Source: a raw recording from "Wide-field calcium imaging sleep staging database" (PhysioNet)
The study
A collection of GCaMP recordings from 12 mice, taken at 16.81 Hz and scored by the authors in 10 s epochs as wake, NREM sleep, REM sleep or artefact. The exact GCaMP line and the recording conditions are not stated.

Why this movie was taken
It is one minute of one recording of mouse Ms7, among many made for sleep staging. The minute was picked to hold a change of state if there was one, not for what it shows, so it may be uneventful. The authors scored 0 to 30 s as REM sleep and 30 to 60 s as awake; scoring is per 10 s, so the exact moment of change is not given. No stimulus is mentioned. Single view of the whole dorsal cortex, front apparently up; outside the brain is black. Grey level reports the GCaMP calcium signal: mid-grey baseline, white +1.9%, black -1.9%, one contrast throughout. The whole-brain mean appears to have been removed, so shared slow waves are hidden and regions can look opposed. Single cells are not resolved. 504 frames over 60 s, each the mean of 2, enlarged 4-fold. Scale not recorded; no regions are labelled.

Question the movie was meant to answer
Does the spatial pattern or timing of cortical calcium signal differ between the scored states, and if so where and when?

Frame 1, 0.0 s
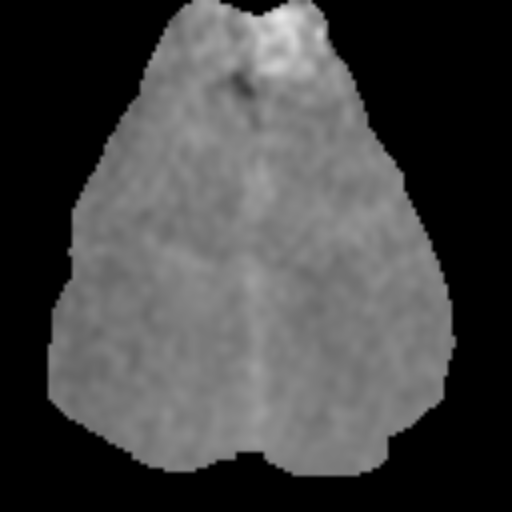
The dorsal cortex of a mouse is being filmed through GCaMP, whose fluorescence rises when calcium enters active neurons, so each point pools the spiking and synaptic activity of many cells and their processes. If the front is up, frontal and motor cortex lie anteriorly, somatosensory areas laterally, visual cortex at the back, and retrosplenial cortex along the posterior midline. Thalamic input, long-range connections and callosal fibres usually coordinate these areas across the hemispheres, while brainstem and basal forebrain neuromodulators set the brain state. In other work, REM combines high cholinergic tone with near-silent noradrenergic and serotonergic neurons, and waking restores those monoamines along with movement and sensory input. The minute tests whether regional activity reorganises across that switch.

The mouse is in scored REM, and most of the cortex sits close to the whole-brain mean, with only a faintly raised posterior midline strip, perhaps retrosplenial cortex or signal from the overlying venous sinus. The exception is the front, where one side is clearly raised and the other is not. This may be local frontal activity, or olfactory bulb if the view reaches it, but its one-sidedness also allows a blood-volume or movement effect. The narrow dark streak beside it probably follows a vessel. One frame cannot separate these, and any shared rise or fall has been subtracted.

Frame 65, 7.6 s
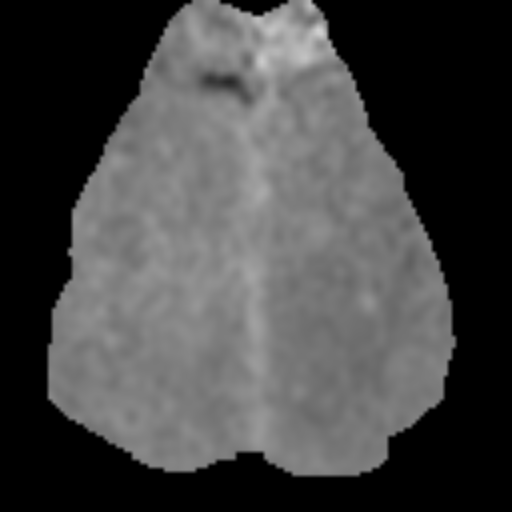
During scored REM, the cortex shows no sustained regional reorganisation: both hemispheres stay near the subtracted mean, with only a weak central-to-posterior deficit of about 0.1% on one side, which persists but stays barely visible. The strongest changes follow vessels. The midline strip turns dark by 1.3 s, bright by 2.5 s, fades, and is bright again at 7.6 s. Because it runs nearly the full length of the brain, forks at the front when dark and is joined then by a faint oblique branch across one hemisphere, it now fits the superior sagittal sinus and its tributaries better than retrosplenial cortex.

The sinus may shift through blood volume or slight brain movement. It may also vary less than the surrounding cortex, so subtracting a shared cortical rise would darken it and a shared fall would brighten it, making its reversals a possible trace of hidden global activity.

The frontal fork behaves differently. Around 3.3 s it darkens by more than 1% on both sides of the midline while the sinus stays bright, then brightens briefly near 5.7 s, so local venous blood or movement probably drives it. Ahead of it, probably over the olfactory bulbs, the one-sided rise falls below the mean at 3-5 s and returns by 7.6 s. It therefore fluctuates within REM and cannot by itself mark a state change.

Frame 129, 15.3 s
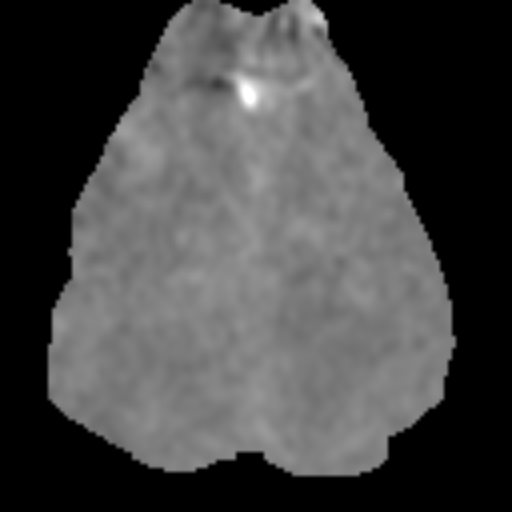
The mouse remains in scored REM, and cortical activity shows a slow, weak swell rather than a lasting change of pattern. One hemisphere's central cortex, perhaps somatosensory and parietal, sits about 0.2% above the mean until 13.8 s, then falls back by 14.8 s. Across the whole area this is several times the moment-to-moment flicker, so it is probably real regional activity or blood change, although it is faint to the eye. The opposite side joins it only briefly near 13.3 s, as the sinus dips.

The dominant change is vascular or mechanical. The one-sided streak at the frontal fork, probably a vein draining toward the sagittal sinus, is mostly dark until about 11 s, bright at 11.5-12.5 s, dark at 13.3-14.3 s and bright again near 14.8 s. Where it meets the midline it reverses about nine times in this interval. Such confined, one-sided reversals are unlikely to be cortical calcium. The bright-dark pair at 15.3 s would suit a small vessel shift or blood redistributing between segments. In other mouse work, REM brings large cerebral vasodilation [PMC7758068].

The midline strip does not reverse with this spot, so mean subtraction alone cannot explain both.

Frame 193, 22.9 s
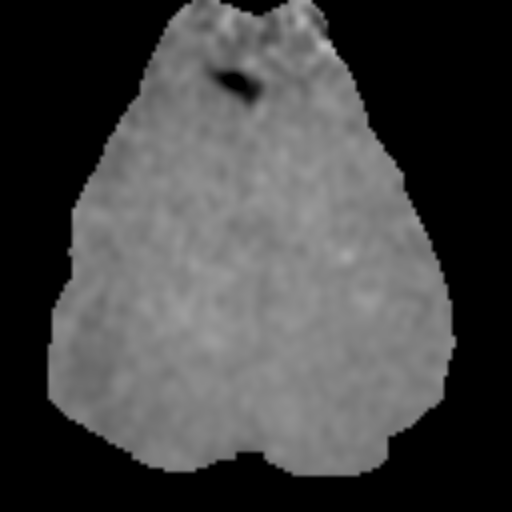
The mouse is still in scored REM, and the weak cortical swell becomes bilateral. The central cortex of one hemisphere, perhaps somatosensory, rises to about 0.25% above the mean from 19 s, and the opposite side, which had been slightly below it, climbs to about 0.15% by 20.5 s. This slow, shared drift could be neural or vascular, and is no clear change of state. A thin oblique band in the second hemisphere at 21.6 s follows the course of the branch that was dark at 1.3 s, so it is probably the same vein brightening; it is gone by 22.9 s.

The frontal vessel stays dark throughout 15.6-22.9 s, though its strength varies. At 19.1 s the darkening crosses the midline along the frontal-olfactory border, fitting the venous confluence there. More blood absorbing light, as REM vasodilation could produce, is plausible; tissue movement is not excluded.

The sagittal sinus is bright from about 15.8 to 20 s and fades by 20.5 s while the frontal vessel stays dark. Uniform venous filling would darken both, so the sinus signal may instead reflect a subtracted global fall.

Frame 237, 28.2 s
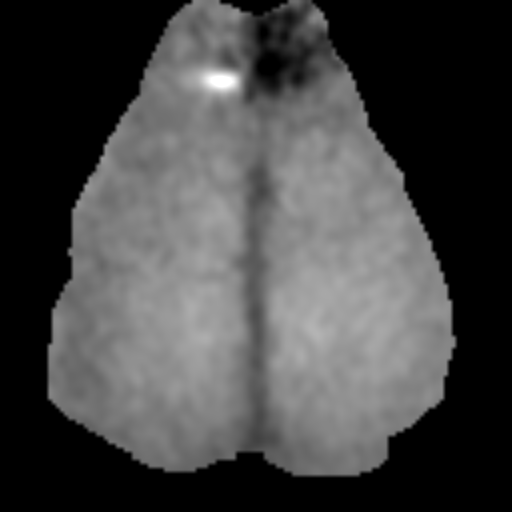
Still in scored REM, the cortex now shows its clearest bilateral pattern: at 28.2 s central areas of both hemispheres, perhaps somatosensory and parietal, sit about 0.3-0.5% above the mean. The sagittal sinus between them darkens, faintly and posteriorly at 23.7 s, more clearly from 25.5 s, then abruptly along most of its length by 28.2 s, to 0.6-0.9% below the mean. A calcium rise shared by both hemispheres, with the less variable sinus pushed down by mean subtraction, would fit; sinus filling or brain displacement could also contribute. An early arousal is possible just before scored waking, but the sinus was also briefly dark at 1.3 s, so this is not yet a state marker.

The frontal vessel is dark at 24.3 s, bright at 24.7 and 26.4 s, dark at 27.3 s and bright at 28.2 s. Such quick reversals favour movement or pulsation, perhaps from breathing or REM twitches, and weaken my earlier suggestion of sustained vasodilation there. The opposite olfactory region behaves otherwise: it starts to darken at about 22.5-23 s, stays 0.4-0.9% below the mean through most of this interval and passes 1% by 28.2 s. This slow, one-sided fall suits growing blood absorption or a lasting tissue shift better than a twitch.

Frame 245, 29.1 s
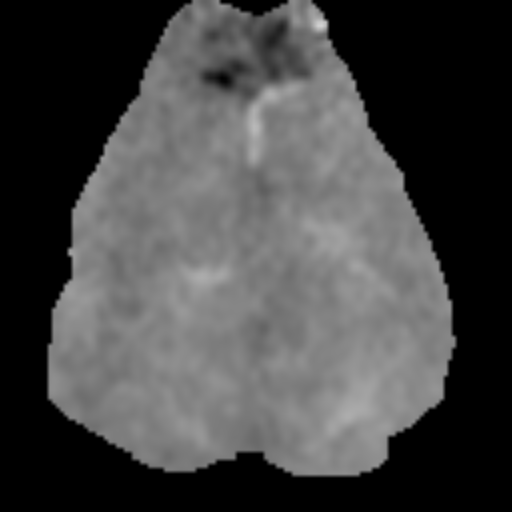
Just before scored waking, the mouse's brain leaves the bilateral REM pattern abruptly. Central and posterior cortex stays slightly raised beside a dark sagittal sinus until 28.7 s. By 29.0 s both have weakened, and by 29.1 s the sinus contrast is nearly gone. A twitch or an early arousal could cause so quick a switch, but behaviour is not shown.

The frontal veins change first: the one-sided bright segment lengthens toward the midline by 28.5 s and reaches the opposite tributary at 28.7 s. This ordered spread supports a connected venous confluence, where blood redistribution may add to the movement I favoured earlier. By 29.0 s the segment has gone dark, and at 29.1 s the anterior sinus and opposite tributary are bright.

Short bands now appear in the central cortex of both hemispheres, with fainter ones posteriorly. One follows the oblique branch that was dark at 1.3 s and bright at 21.6 s, so these are probably draining veins rather than strips of active cortex. Veins turning bright as the surrounding cortex drops would fit vessels that vary less than the subtracted mean; slight tissue displacement could add to it.

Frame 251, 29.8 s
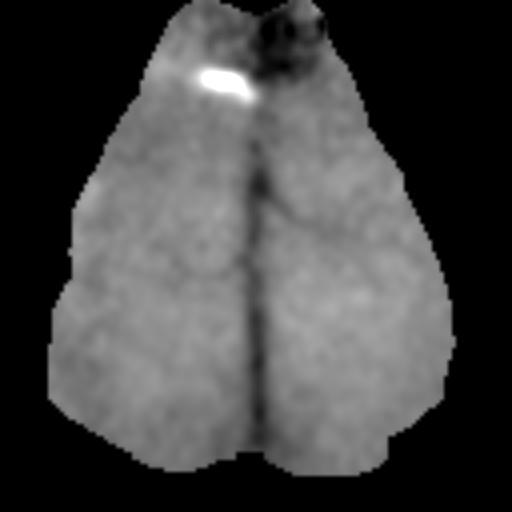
In the last second of scored REM, the brain probably begins to arouse: from 29.3 s the sagittal sinus darkens steadily, and by 29.8 s a thin tributary crossing one hemisphere darkens with it, while central cortex on both sides sits slightly above the mean. A calcium rise shared across cortex would leave vessels behind once the mean is subtracted, and half a second is quick for vessel dilation. Venous filling or displacement could still contribute, and the 10 s scoring allows waking to start slightly early.

The one-sided frontal vein does the opposite, flipping from dark to bright by 29.2 s, saturating by 29.3 s and reaching the midline by 29.7 s, while the opposite olfactory region stays dark, as it has since about 23 s. This asymmetry suggests brain movement or local venous emptying, perhaps from a body movement. The anterior sinus loses its brightness by 29.6 s.

The short central bands have faded by 29.3 s and the posterior one soon after. The tributary that darkens at 29.8 s runs along one of the same paths, so a single vein has reversed sign within 0.7 s as the cortex around it rose. The bands therefore mark vessels, not a new regional state.

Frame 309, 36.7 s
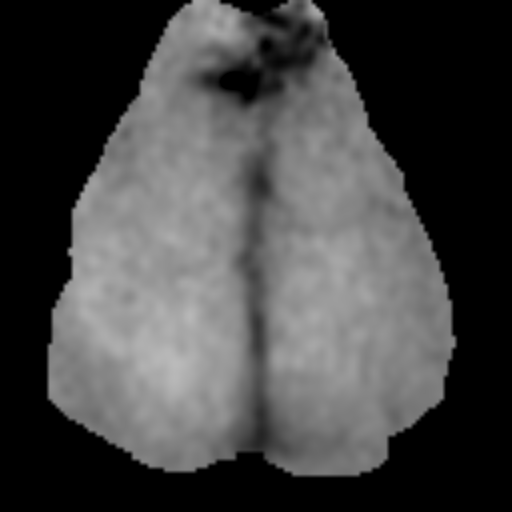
Now in scored waking, the brain holds a pattern that was brief in REM: the sagittal sinus stays about 0.5% below the mean throughout, varying in depth, and the olfactory region on one side stays 1-1.5% below it, continuing a fall that began near 23 s. Central cortex of both hemispheres, perhaps somatosensory and parietal, is raised by 0.2-0.5% from about 31.5 s, up from 0.1% or less in early REM. One hemisphere's lateral margin also sits 0.2-0.4% high from about 31 s. By 36.7 s the rise is strongest posteriorly on that side, perhaps in parietal or visual cortex.

A sustained calcium rise on waking would fit. But over seconds blood can contribute too: in other mouse work arterioles dilated in REM constrict to baseline within a few seconds of waking [PMC7758068], and less absorbing blood would brighten cortex without any calcium change.

The frontal vein still reverses, thinning and brightening into the anterior sinus at 31.0 s, mostly dark at 33.3 s, bright at 34.5-35.5 s and strongly dark at 36.7 s. It therefore follows movement or local blood flow rather than state. The thin tributary turns bright at 30.2-30.6 s, with its partner in the other hemisphere, and is lost by 31.0 s, as expected of veins in cortex whose level briefly dipped.

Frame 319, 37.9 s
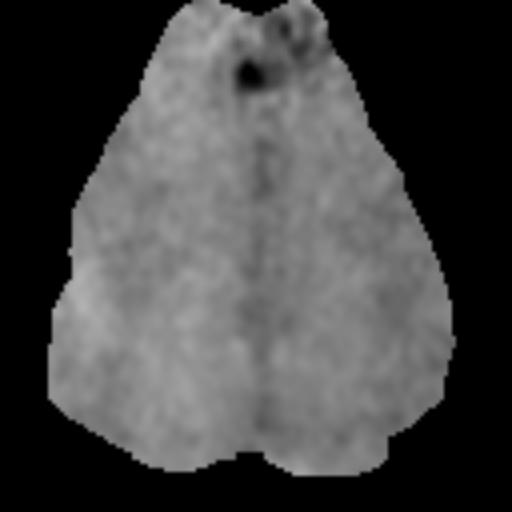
About 8 s into scored waking, the pattern I described as held lets go: the sagittal sinus fades at 37.0-37.1 s, darkens again at 37.3-37.6 s, and is barely visible by 37.9 s, as the cortical rise flattens, first in one hemisphere. It had lasted about 8 s, beginning just before the scored change, so it looks like a transient of awakening rather than a steady signature of waking. Swings within a few tenths of a second are quick for vessel dilation. They better suit shared cortical calcium changes exposed by mean subtraction, or brain movement. The thin bright line along the anterior sinus at 37.0-37.1 s suggests some displacement.

The other hemisphere's lateral margin, perhaps lateral somatosensory or auditory cortex, has been raised since about 31 s and peaks near 0.5% at 37.1 s, easing to 0.3% by 37.9 s. It outlasts the sinus swings, so it may be local activity, though one-sided movement or blood change remains possible.

The frontal vein stays dark but shrinks to a spot near the midline as the olfactory darkening weakens, so these frontal signals probably share a mechanical or vascular cause that is easing.

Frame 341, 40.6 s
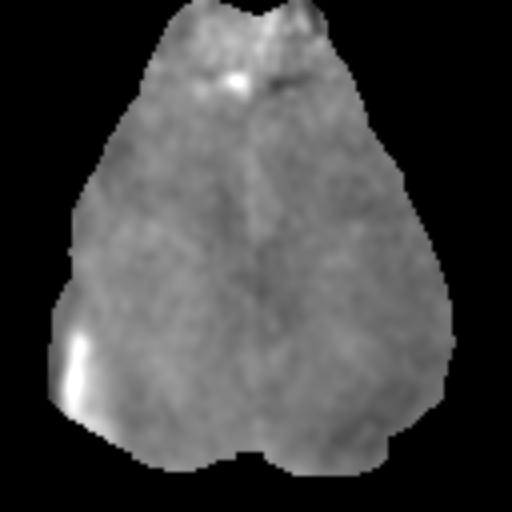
About 10 s into scored waking, one hemisphere develops the strongest sustained signal so far away from the frontal veins. Its posterior-lateral margin, near auditory or lateral visual cortex, brightens from about 38 s, passes 1% by 39.0 s, and stays saturated to 40.6 s. A local calcium rise is possible, but the narrow strip hugging the edge of the view equally suits a marginal vein losing blood or tissue moving there. The opposite posterior-lateral cortex sinks over the same seconds, to about 0.45% below the mean, as a sideways shift or roll of the brain might produce. The early lateral rise I treated as possible local activity is therefore less secure.

The central cortical rise has meanwhile gone, and the olfactory region that had been dark since about 23 s recovers, crossing above the mean by 40.3 s.

The frontal confluence darkens and extends along its tributaries by 39.0 s, breaks up at 40.1 s, and turns bright on one side at 40.6 s, while the opposite tributary stays dark. The sagittal sinus flips from dark at 39.1 s to bright at 39.6 s. These unsynchronised reversals fit waking movement with changing venous blood, whereas the marginal signal builds steadily and probably has a separate, slower component.

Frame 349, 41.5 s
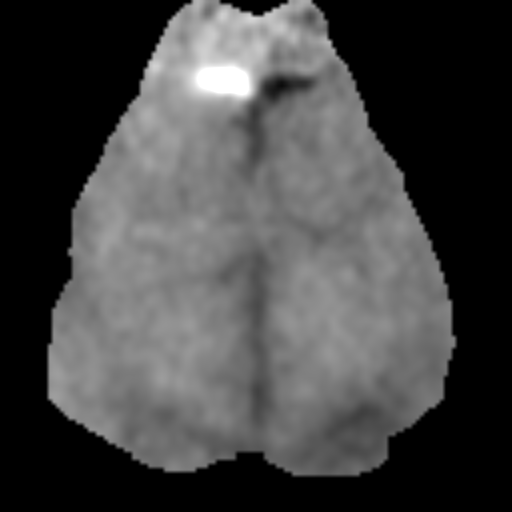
About 11 s into scored waking, the signal at one hemisphere's posterior-lateral margin switches off: it is saturated until 40.9 s, fades at 41.0-41.2 s and is gone by 41.4 s, after about 3 s. GCaMP decay could be this fast, but so could tissue or marginal-vein displacement being released. The opposite posterior-lateral dip outlasts it, which weakens my idea that one sideways roll produced both.

As the margin fades, the frontal vein's bright spot widens by 40.9 s and stays saturated, while the opposite tributary is dark beside it. This antisymmetric pair probably reflects a shift of brain or venous blood across the confluence.

The sagittal sinus darkens at 41.2 s, weakens at 41.4 s and returns at 41.5 s with faint oblique branches in both hemispheres. Central cortex then sits only about 0.1% high, while posterior cortex is 0.1-0.3% below the mean. Veins lagging a small central calcium rise would fit, though the flicker also suits pulsation or movement. The branches follow the vein paths seen around the REM-wake transition, so these veins show up in both states.

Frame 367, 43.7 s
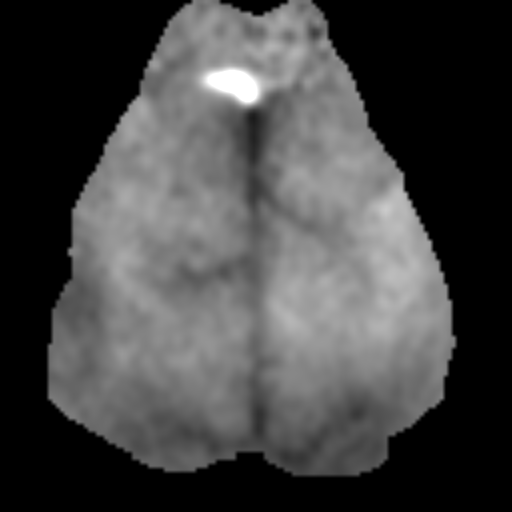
About 13 s into scored waking, the two hemispheres become lopsided in two surges. The lateral cortex of one, perhaps lateral somatosensory or auditory, rises to about 0.55% at 42.6 s and 0.75% at 43.7 s; its central cortex rises with it each time but returns to the mean between, near 43.1 s. The opposite lateral margin falls below the mean, and posterior cortex on both sides, perhaps visual and retrosplenial, drops by about 0.4% around each surge. One-sided calcium activity, as sensory input or movement could drive, is plausible. The opposing margins also fit a slight brain roll or blood shift.

The sagittal sinus nearly vanishes at 42.2 s, darkens with an oblique branch in each hemisphere at 42.6 s, blurs by 43.1 s, and darkens strongly with the same branches at 43.7 s. Their fixed paths identify them as probable veins draining to the sinus, exposed by shared cortical rises, movement or changing blood volume.

The frontal bright spot stays saturated, but its dark partner does not persist: it turns bright at 42.4 s and dark at 42.7 and 43.8 s, in step with the surges. A single sustained shift across the confluence is therefore less likely, and the frontal veins seem to join the cortical swings.

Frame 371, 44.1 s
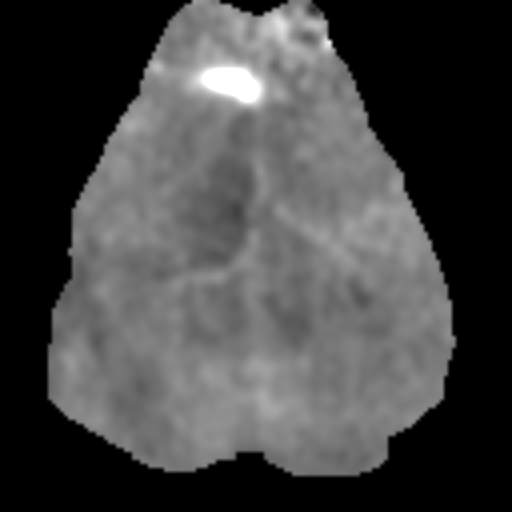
About 14 s into scored waking, cortical activity probably peaks and then falls back within a quarter of a second. The one-sided lateral rise spreads through that hemisphere's central cortex by 43.9 s, reaching about 0.65%, while the sagittal sinus and both oblique veins stay dark. By 44.0 s the rise weakens laterally and reaches posterior cortex on both sides, perhaps visual and retrosplenial, which had been below the mean. Posterior cortex also peaked just after the surge at 42.6 s, so this lateral-to-posterior order has occurred twice and could be a travelling calcium wave.

By 44.1 s the sinus and both veins turn faintly bright as one hemisphere's medial cortex, perhaps motor or trunk somatosensory, dips. Joint reversal of separate vessels is too quick for vessel dilation and fits them varying less than cortex around a subtracted mean, though brain movement could also do it. The dip begins beside the sinus at 44.0 s and ends sharply at the vein, so a purely neural origin is uncertain.

The saturated frontal spot barely changes, but around it the midline confluence, the opposite tributary and the olfactory region beside it all brighten by 44.1 s. Movement or a venous pressure change linking front and cortex is therefore possible. The lateral imbalance I called lopsided has largely gone.

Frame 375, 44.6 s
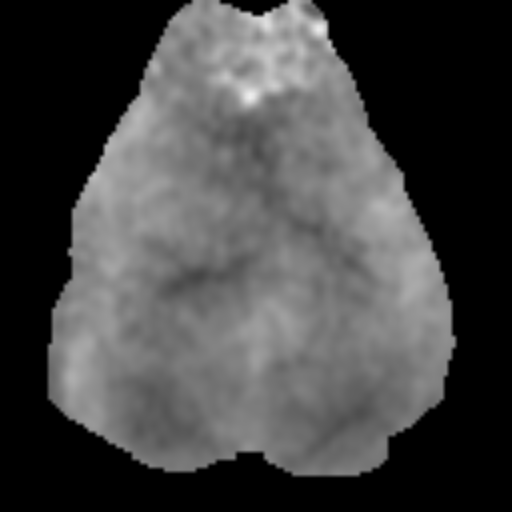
About 14.5 s into scored waking, the one-sided medial dip becomes bilateral: by 44.4 s, medial and central-to-posterior cortex on both sides is below the mean, with the lateral margins slightly raised. A coordinated fall in calcium, perhaps linked through callosal or thalamic pathways, would fit. The sagittal sinus brightens along its whole length then, as a less variable vessel would around a subtracted fall.

That explanation is incomplete. By 44.6 s both oblique veins are dark again and the anterior midline has darkened, while the posterior midline stays faintly raised. Connected vessels taking different signs need regional cortical differences, blood redistribution or movement as well.

The frontal signal reaches the opposite tributary by 44.5 s, then collapses to a small spot by 44.6 s. Because this coincides with the darkening of the oblique veins, a body movement or venous pressure change could trigger both. So abrupt a loss is unlikely to be GCaMP decay.

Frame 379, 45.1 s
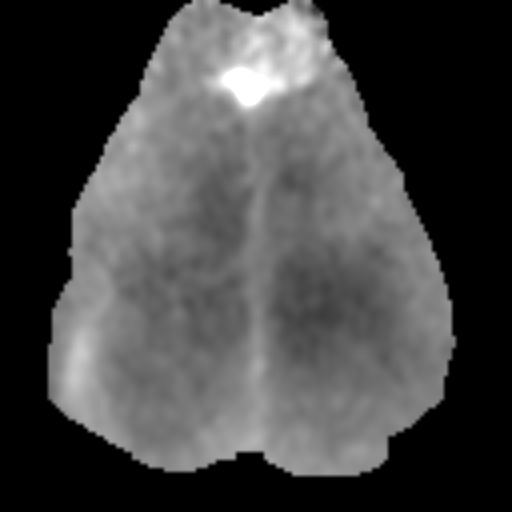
About 15 s into scored waking, the cortex swings back to a bilateral fall: by 45.0 s medial cortex on both sides dips, and by 45.1 s central-to-posterior cortex, perhaps parietal and somatosensory, is well below the mean, more deeply in one hemisphere. The sagittal sinus is then bright posteriorly and faint anteriorly, as a less variable vessel would be around falling cortical calcium. The broad patch suits neural tissue better than a vessel, but a thin branching streak, probably a vein, darkens there first, so movement or blood may contribute.

Just before, at 44.7 s, one oblique vein darkens continuously into the anterior sinus, supporting its identification as a draining vein; it fades by 44.9 s. The frontal spot regrows as this happens and spreads across the midline by 45.1 s, with one olfactory region raised.

The lateral rise and dark veins have now recurred at 42.6, 43.7 and 44.6-44.7 s, about once a second, and posterior cortex rises roughly a third of a second after each. An ordered delay could mean a repeated calcium wave, but veins and olfactory region swing at the same rate, so rhythmic body movement or breathing effort is as likely. The posterior-lateral margin that saturated earlier is bright again, reaching 0.8%.

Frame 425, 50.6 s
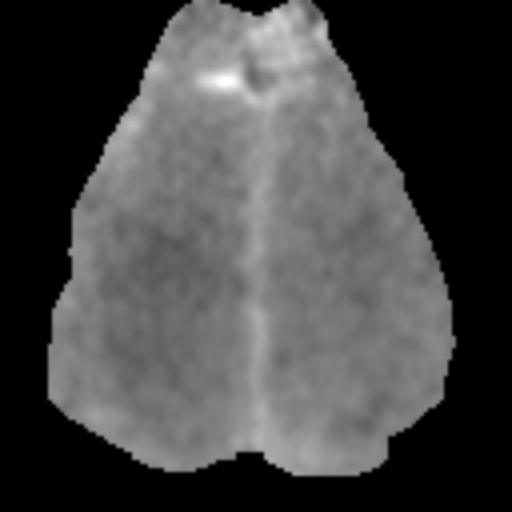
About 16 to 20 s into scored waking, the bilateral fall becomes the deepest and most sustained cortical pattern so far. Central-to-posterior cortex on both sides, perhaps somatosensory and parietal, stays 0.5-0.75% below the mean from 46.0 to 48.5 s and then weakens; by 50.6 s one hemisphere is nearly level but the other is still about 0.35% low. The sagittal sinus is bright in nearly every view, so the once-a-second swings give way to a slower event. A calcium fall is possible. However, a dip developing over the seconds after the rise at 43.7-43.9 s also suits delayed functional hyperaemia, with extra blood absorbing light, if blood absorption was not corrected.

The lateral edge of one hemisphere does the opposite: its posterior-lateral margin peaks near 1% at about 45.9 s and fades only by 49.6 s, with the lateral cortex above it raised by 0.4%. A contrast between centre and edge could be neural, but also fits a slight roll or blood shift.

A thin bright line at 46.0-47.8 s crosses one hemisphere on a different course from its oblique vein, between the frontal and central dips, so it may be another vessel or a spared strip of cortex. The opposite oblique vein is dark at 46.9 s.

The frontal spot shrinks between 46.0 and 46.9 s into a thin line along the venous confluence, well before cortex recovers, but stays raised. The two signals therefore separate again, weakening the link I proposed.

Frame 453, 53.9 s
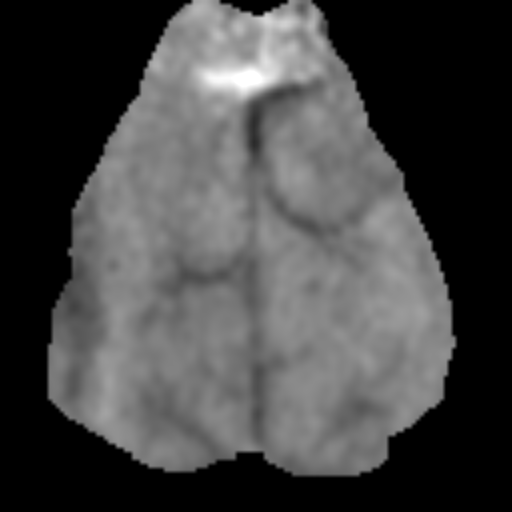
About 21 to 24 s into scored waking, the cortex swings from another dip into the minute's clearest venous pattern. The fall was not finished: central cortex of one hemisphere, perhaps somatosensory, deepens again to about 0.5% below the mean at 51.2-51.7 s while its posterior-lateral margin brightens a third time, and both hemispheres dip at 52.8 s. By 53.9 s one hemisphere is level, the other still 0.2% low, while the sagittal sinus, an arched vein in each hemisphere and fainter posterior branches are all dark.

Cortex recovering toward the mean, leaving less variable vessels behind, could explain part of this. It cannot explain everything. One arched vein is already visible at 52.2 s within the dip, the most anterior sinus is dark from 51.7 s while its posterior part flickers, and the veins deepen through the second before 53.9 s, ending far darker than cortex is raised. Such a gradual build-up suits venous filling or less oxygenated blood, with displacement possible, as the bright frontal confluence, widest at 53.3 s, shrinks beside a newly dark tributary. The same lateral margin turns dark, by about 0.4%, consistent with movement or blood there. Scored state does not change.

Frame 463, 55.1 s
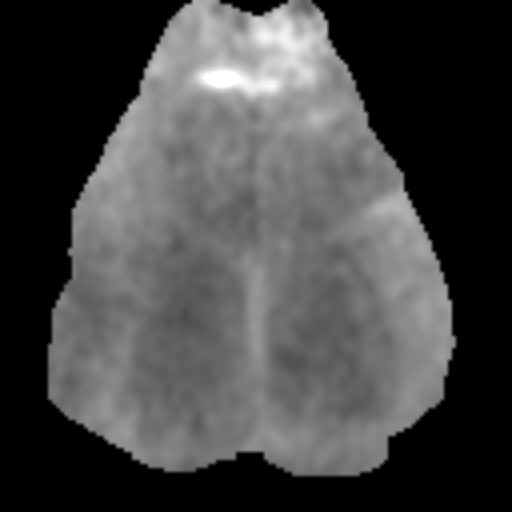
About 24 to 25 s into scored waking, the recovery of cortex seen at 53.9 s ends in a new bilateral fall. The arched and posterior veins and the anterior sinus fade between 54.5 and 54.8 s. Between 54.8 and 55.1 s, central-to-posterior cortex on both sides, perhaps somatosensory, parietal and visual, drops by 0.2-0.3%, leaving the sinus bright between the two dips. Dark veins followed by such a fall within about a second also occurred at 43.7-45.1 s. That order could suit delayed hyperaemia, but a drop within 0.3 s is too quick for vessel dilation alone, so a calcium fall or movement is likelier for this onset. One hemisphere was already about 0.2% low, so only the other falls from the mean.

At 54.3 s both frontal tributaries and the sinus are briefly dark together, supporting one connected venous system; the one-sided bright segment is saturated again by 55.1 s. One hemisphere's lateral cortex is raised, most at 54.5 s, dipping at 54.8 s and rising again, but its sharp front edge suggests a vessel or displacement may contribute.

